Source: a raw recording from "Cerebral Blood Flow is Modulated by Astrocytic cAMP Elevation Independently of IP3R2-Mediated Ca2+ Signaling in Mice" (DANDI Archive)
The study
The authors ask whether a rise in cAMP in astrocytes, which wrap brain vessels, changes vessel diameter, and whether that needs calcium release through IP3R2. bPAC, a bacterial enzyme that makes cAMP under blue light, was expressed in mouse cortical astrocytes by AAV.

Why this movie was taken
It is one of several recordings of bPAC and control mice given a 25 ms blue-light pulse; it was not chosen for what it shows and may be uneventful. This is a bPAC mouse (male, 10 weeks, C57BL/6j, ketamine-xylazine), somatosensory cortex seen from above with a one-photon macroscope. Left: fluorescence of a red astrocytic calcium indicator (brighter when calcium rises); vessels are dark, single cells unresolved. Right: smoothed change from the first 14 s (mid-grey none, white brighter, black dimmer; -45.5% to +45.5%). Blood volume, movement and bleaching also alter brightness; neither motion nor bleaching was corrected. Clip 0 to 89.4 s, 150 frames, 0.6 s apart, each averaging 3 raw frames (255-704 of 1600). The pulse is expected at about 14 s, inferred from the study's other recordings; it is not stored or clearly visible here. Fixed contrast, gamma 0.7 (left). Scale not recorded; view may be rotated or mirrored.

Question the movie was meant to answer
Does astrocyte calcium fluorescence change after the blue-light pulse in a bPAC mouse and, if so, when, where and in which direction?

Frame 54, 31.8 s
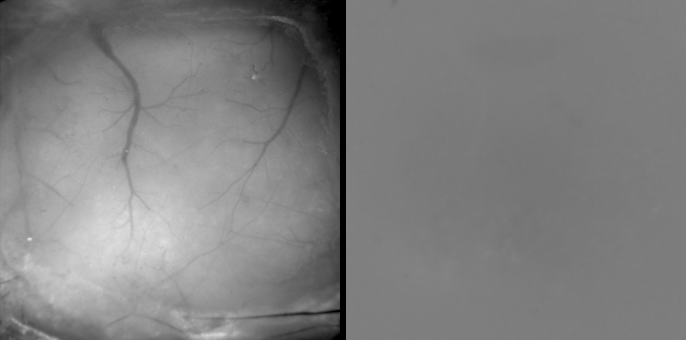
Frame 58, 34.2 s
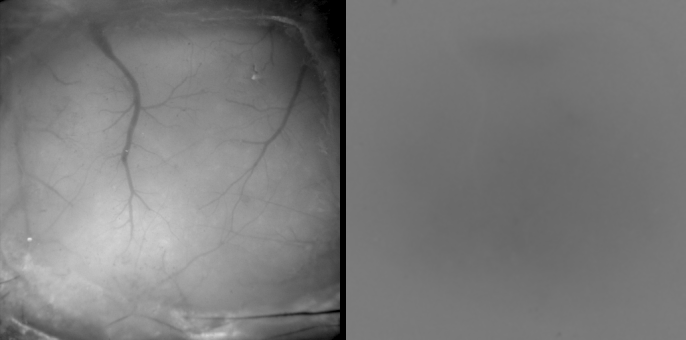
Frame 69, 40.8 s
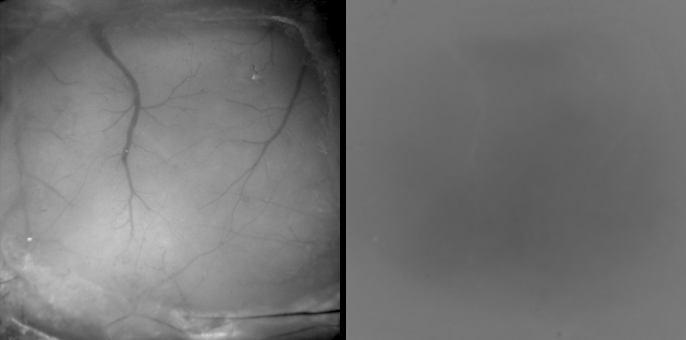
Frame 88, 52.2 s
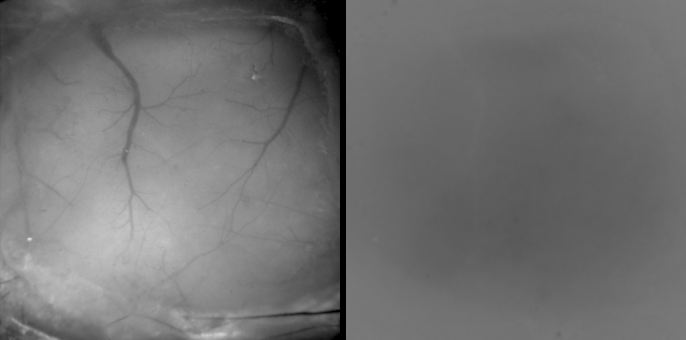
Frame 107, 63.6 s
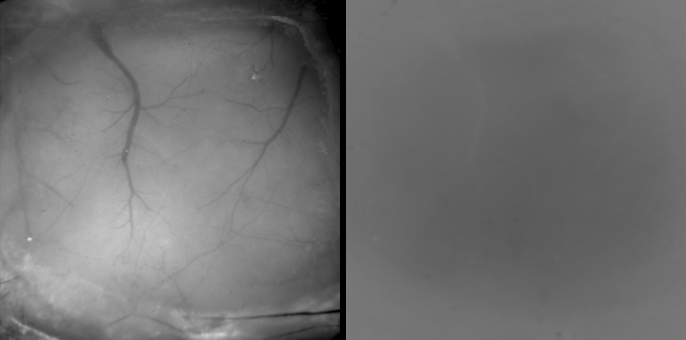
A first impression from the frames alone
A long low plateau that mirrors where the calcium rise occurred. Seen: dimming appears by 31.8 s, including in the detached upper patch that had responded, reaches about 12 to 13% below baseline by 40.8 s and lasts to the end. Its map resembles the earlier response, especially its broad late form. Inference: a brief event leaves a state lasting more than three times longer, such as calcium held low by depleted stores, cAMP-dependent extrusion, or dilation of small vessels in the tissue that responded. Uniform bleaching would not reproduce the upper patch, though extra photobleaching of the bright, calcium-bound indicator during the peak could, and that alternative is not in the notes.

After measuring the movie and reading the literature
Astrocyte signal dips after its light-triggered surge
In four of four recordings from mice whose astrocytes make cAMP under blue light, the calcium-dye glow fell a few percent below its starting level after the light-triggered surge, most where the surge was largest, but whether this is low calcium, extra blood or another change in the dye could not be tested.

The cause of this dimming cannot be tested here: there is no reflectance channel, inert fluorophore or longer clip. What can be tested is whether it exists, where, and whether it needs bPAC.

It exists. In the main movie brightness rises 32% by 22 s, crosses its starting level near 31 s and sits about 10% below from 41 s to the end, deepest, -12%, where the response was largest. The raw panel is not corrected for bleaching, and this movie was already fading at 8% per minute, so I compared three drift corrections. They put the core step at 5.9 to 10.0% in the main movie, and at 4.8-6.1, 1.6-3.8 and 4.4-5.6% in the other three bPAC movies; under the two models using late data, 2 of 2 controls lie within 0.2% of zero. So 4 of 4 bPAC movies, probably three mice, step down, and 2 of 2 controls only fade. The groups also differ in sex and by a week of age.

The spatial match is real but less telling than it looked. Excess dimming tracks the surge (r about -0.97 in 4 of 4), but any indicator-linked change, bleaching included, would draw much the same map: pre-pulse fading already resembles it. The upper patch adds nothing; a similar band appears in a control.

The state is not simply flat. Core-periphery contrast shrinks over the next 40 s in 4 of 4 bPAC movies and grows in 2 of 2 controls. Absolute brightness in the core climbs in only 2 of 4, and still falls slightly in the main movie. Persistence to the end of the main movie depends on the drift model.

Activity-dependent bleaching predicts at most 0.5%, too little if bleaching follows brightness. Three explanations remain. Added blood volume where cAMP rose fits the source title and a report that astrocytic cyclase activation raises flow, but surface vessels do not widen in any movie; capillaries are untested. Calcium below rest fits the grading, but two of four movies show a dip component not tied to the surge. A pH-like indicator effect is untested. I lean slightly to blood volume (0.42 against 0.33 for calcium); this is judgement.

The source paper could not be opened and may plot the dip. The nearest paper opened, PMC12554215, measures flow, not this. What is left as new is narrow: in these four movies an uncorrected bPAC calcium trace has a pulse-locked negative phase that needs a reference channel before it is read as calcium.

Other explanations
(a) Calcium truly below rest (store depletion, cAMP-dependent extrusion or reduced entry), 0.33. For: needs bPAC, excess nearly proportional to the surge; with zero intercept in 2 of 4 (main, 19). Against: non-zero intercept in the other 2 (-0.57 in 14, -1.27 in 26), so part of the dip there is not tied to the surge; no inert reference. (b) Other indicator change such as pH or cell volume, 0.12; untested. (c) Extra bleaching of the bright indicator, 0.05. Against: extra exposure times the pre-pulse bleach rate predicts 0.07-0.51%, under the smallest estimate of the step in every movie; absolute recovery in 2 of 4. Not fully excluded: the budget assumes bleaching proportional to brightness, and the main movie and 26 do not recover in absolute terms. (d) Ordinary bleaching over an uneven indicator field, 0.08 as the cause of the step, since 2 of 2 controls lack a step; but it supplies part of the raw -12% (about 2 to 6 points, depending on model) and much of the map resemblance: the pre-pulse slope map correlates with the peak map at r = -0.45 to -0.93, and the 14-to-13 baseline ratio with the dip map at 0.96 (0.85 high-pass). (e) Lateral motion: excluded at about 0.3 px and above. Focus change was not measured separately.

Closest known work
Nearest: PMC12554215 (opened in passages): light-driven cyclase in cortical astrocytes of anaesthetised mice raises cortical blood flow. Same manipulation in kind; it measures flow, and no calcium-indicator undershoot was seen in the passages read. Left as new: only the negative, surge-graded fluorescence phase after a bPAC pulse in these movies, cause unknown. PMC12119086 (opened): haemodynamic occlusion alters GFP fluorescence, widefield included; neurons, no cAMP. PMC5290324 (passages): light alone dilates arterioles under ketamine-xylazine with astrocyte GCaMP dF/F -4 +/- 1%; longer light trains, no bPAC; here the 2 pulsed controls show no step. PMC10487464 (by keyword): opto-Gq astrocyte calcium and vessels; undershoot not found by keyword. PMC12440239 (by keyword): ChR2 astrocytes; modelled store depletion reduces later spiking, not baseline. PMC4468581 (passages): ChR2 astrocytes, transient flow increase. PMC13355343 (passages): calcium-cAMP crosstalk in bulb astrocytes; no matching dip found.

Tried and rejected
Surface-vessel dilation: no widening in 6 of 6, with synthetic positive control. Vessel-to-tissue ratio: no vascular signature, not decisive for capillaries. Response-dependent bleaching as main cause: unlikely by exposure budget. Upper patch as evidence: dropped. My earlier statement that most of the late main dip is drift: withdrawn, because two of three drift models leave a 9.6-10% core step. Recovery between 13 and 14: 14 starts 20-30% dimmer, but order and excitation power are unknown. A check failed on a software argument and was rerun as a check. PROCESSING: the right panel is normalised to the first 14 s without bleaching correction, so drift alone pushes it below zero (both controls show this); smoothing and 3-frame averaging cannot make a step in bPAC only, and the unsmoothed left panel matches. The clip is raw frames 255-704 of 1600, so the end of the state is cut off. Peak maps clip at the display limit; near-clipped pixels were excluded from map correlations and the intercept fit, but not from the core averages or the block-wise r.

